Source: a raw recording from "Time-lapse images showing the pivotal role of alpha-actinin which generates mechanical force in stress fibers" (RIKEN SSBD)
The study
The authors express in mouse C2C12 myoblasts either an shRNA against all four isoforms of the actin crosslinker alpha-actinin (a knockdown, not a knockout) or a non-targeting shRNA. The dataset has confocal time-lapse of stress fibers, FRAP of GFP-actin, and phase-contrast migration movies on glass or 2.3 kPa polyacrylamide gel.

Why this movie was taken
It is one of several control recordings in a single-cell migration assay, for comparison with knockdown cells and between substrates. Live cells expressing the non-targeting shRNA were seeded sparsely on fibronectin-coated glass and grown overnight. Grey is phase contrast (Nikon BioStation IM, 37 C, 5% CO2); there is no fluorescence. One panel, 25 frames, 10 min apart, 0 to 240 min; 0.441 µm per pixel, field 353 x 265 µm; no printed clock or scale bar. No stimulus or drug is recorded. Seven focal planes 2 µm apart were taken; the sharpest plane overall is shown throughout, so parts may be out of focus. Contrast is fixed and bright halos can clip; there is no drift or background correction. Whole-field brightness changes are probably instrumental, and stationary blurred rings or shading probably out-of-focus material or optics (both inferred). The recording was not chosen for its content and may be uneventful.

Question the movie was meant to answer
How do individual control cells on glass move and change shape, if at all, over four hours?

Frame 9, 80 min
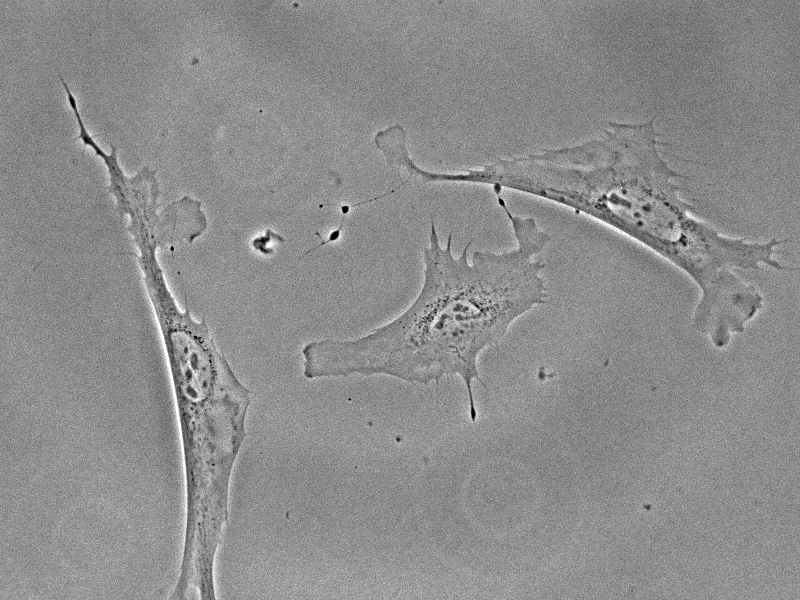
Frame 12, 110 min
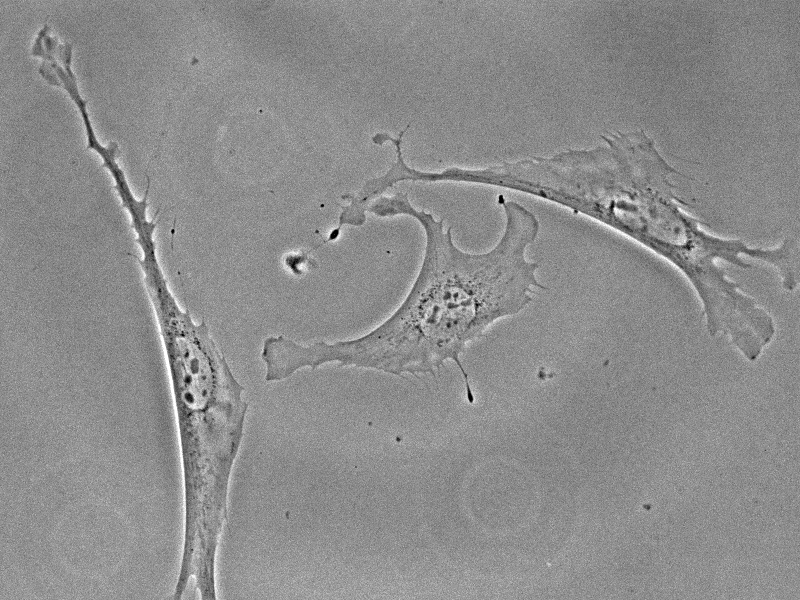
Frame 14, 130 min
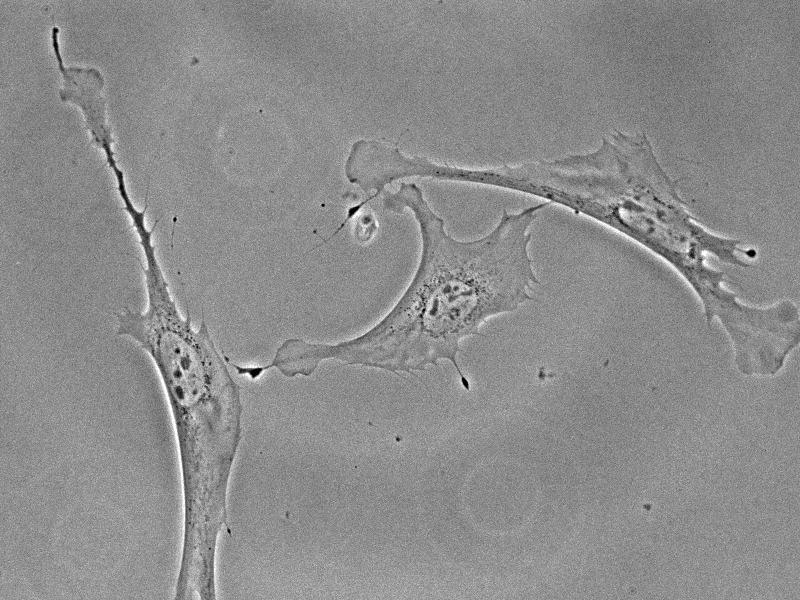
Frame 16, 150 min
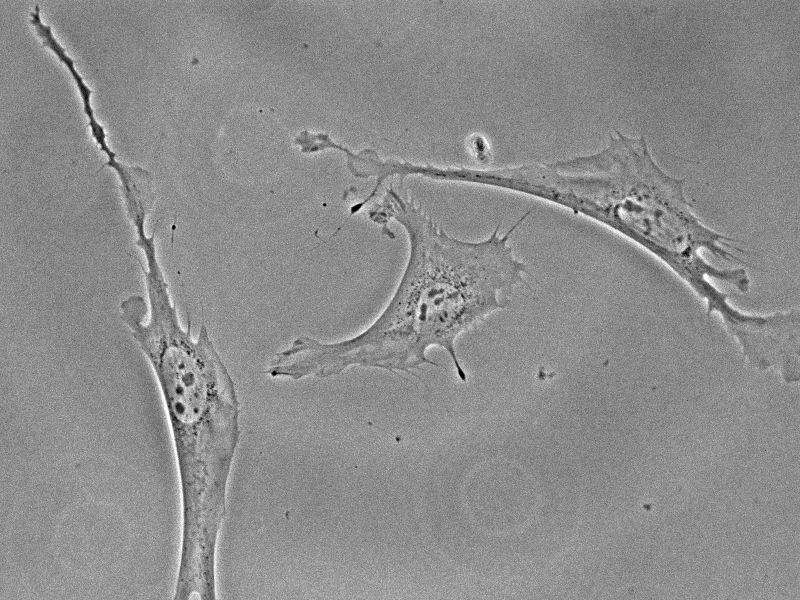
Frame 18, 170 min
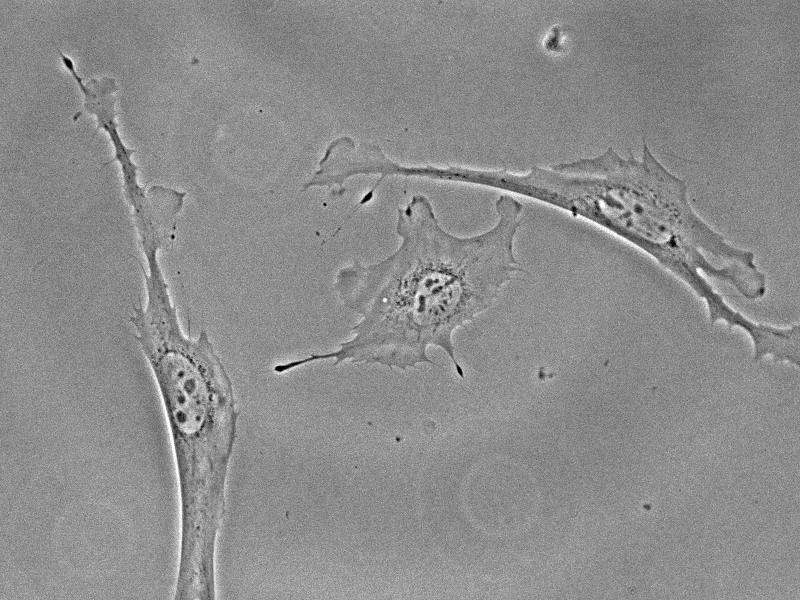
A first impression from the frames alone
Contacted cell loses a long-held corner, shifts its nucleus away and opens a lobe on the far side. Seen: from 0 to 110 min the flank beside the elongated cell's nucleus holds a sharp, nearly fixed corner, as expected of an anchored adhesion. When the central cell's arm touches close by at 120 min, the corner is replaced by a smooth rounded edge that does not regain its point by 240 min. By the same frame the nucleus has moved about 6 µm away from the contact and a lobe has opened on the opposite flank, the only clear one there in the movie; it shrinks by 130-150 min. The notes judged contact inhibition by whether the touching arm collapsed, but the clearer response may be in the cell that was touched. Inference: contact may locally release an adhesion and move protrusion to the far side, or the arm may push mechanically. It happened once, and 10 min sampling cannot order contact, corner loss and lobe opening.

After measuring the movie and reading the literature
Touched muscle cell shifts sideways, cause unproven
In the one ten-minute interval when a neighbour's arm reached it, a single long muscle precursor cell put out a lobe on its other side and began shifting that way, but one event at this frame rate cannot show that the touch was the cause.

Two tests needed to claim a contact response could not be run: which came first, touch or lobe, and how often touched and untouched flanks do this. What follows is one event in one cell.

A long control myoblast holds a pointed corner on its right flank, beside the nucleus. Between 110 and 120 min a neighbour's arm reaches that flank; at 120 min a broad fan stands on the opposite side and the nucleus has moved.

The pixels support much of this. The field does not drift and focus is steady; the movie is single planes, not a projection. The fan is absent at 110 min and about 20 µm out at 120 min. Near the nucleus the left edge, which had crept 3-4 px in 110 min, moves out 13-17 px in the next 40 min. The nucleus takes its largest sideways step, 2.3 µm away from the arm; the 23 other steps are 1.4 µm or less.

Three details need correcting. The corner was not fixed: it had withdrawn about 4.4 µm, blunted and split before the touch. Most of the nuclear displacement ran along the cell, and steps of 5.1 and 6.1 µm had occurred at 30-50 min without contact. The fan did not simply fade: it became a spike, made a second fan at 150 min and left fibres until about 230 min. The event looks like the start of a lasting sideways shift.

The touch as cause has evidence both ways. For it: just below the corner the edge was nearly still until 110 min and then retreated 16-19 px, and lower down retreat sped up about twofold. Known contact inhibition of locomotion dissolves adhesions near contact and moves protrusion away. Against it: corner withdrawal began earlier; the cell makes fans elsewhere in almost every frame; the arm was still about 15 µm away at 110 min, so a 20 µm fan may have started before contact (inference). Lobes, spike loss and apex rounding occur with no contact in view. The upper-right cell showed no lobe opposite its mid-edge touch, though lobes near its touched tail cannot be scored. None of five other films shows the full triad, but they offer few comparable touches.

I put spontaneous reorganisation at about 50% and a contact response at about 40%; the data cannot decide. The dataset record does not mention contact and the source paper was not read. A true response would be of a well-described kind; nearest opened is PMC5482063. Imaging every 10-20 s with an adhesion marker would settle it.

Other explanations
1. Contact-inhibition-like response in the touched cell (about 40%). For: 1 of 1 contact-onset intervals against 0 of 23 others, right direction, flank retreat that starts or speeds up then, known kinds of response. Against: n=1, order unresolved, corner withdrawal began earlier, no adhesion marker. The upper-right cell, touched on its mid-edge at frames 5-9, showed no lobe opposite (0 of 1). Lobes near its touched tail (frames 6-7, 19-20) coincide with touches but cannot be scored: that tip is active without contact too, and the arm overlaps it.
2. Mechanical push by the arm (about 5%): the arm is thin, then beaded and retracting; the nuclear step is mainly axial; the left edge keeps moving after the arm leaves.
3. Imaging artefact (under 5%): drift, focus and brightness excluded; arm overlap hides the corner at frame 13 but the smooth edge persists.

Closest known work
Nearest: PMC5482063 (passages opened): osteoclast contact, or local optogenetic Plexin-B1, makes osteoblast protrusions collapse (about 6 min) and distal protrusions form about a minute later. Same: local withdrawal with distal protrusion. Differs: heterotypic contact at a protrusion, replicated and causal. Left as possibly new: a thin arm touching the flank of a myoblast; seen once, cause unshown.
PMC5988567 (passages opened): colliding neural crest cells lose focal adhesions near the contact from 30 s and protrude away. Same: loss of attachment near contact. Differs: adhesions imaged, cell collisions, N-cadherin dependence; here adhesion is inferred from a corner.
PMC2927909 (passages opened): review; fibroblast contact inhibition, contact by thin protrusions being enough, protrusions formed away from contact, sometimes only one cell responding.
PMC4552721 (search abstract only): N-cadherin and repolarised forces.
One search for C2C12 contact inhibition found no such paper.

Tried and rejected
Whole-nucleus template tracking drifted; replaced by one hand-seeded nucleolus, which also carries nuclear rotation. Flank trace not used where the arm overlaps (frames 13-15 near the corner) or where it jumps on the upper flank. Left-halo maximum rejected at rows 300-340 and at row 360 from frame 18. On rechecking a check, an earlier reading that the whole flank retreated at a steady rate was dropped: rows 405-420 did not. No matched event count across cells was made; other movies were judged by eye.

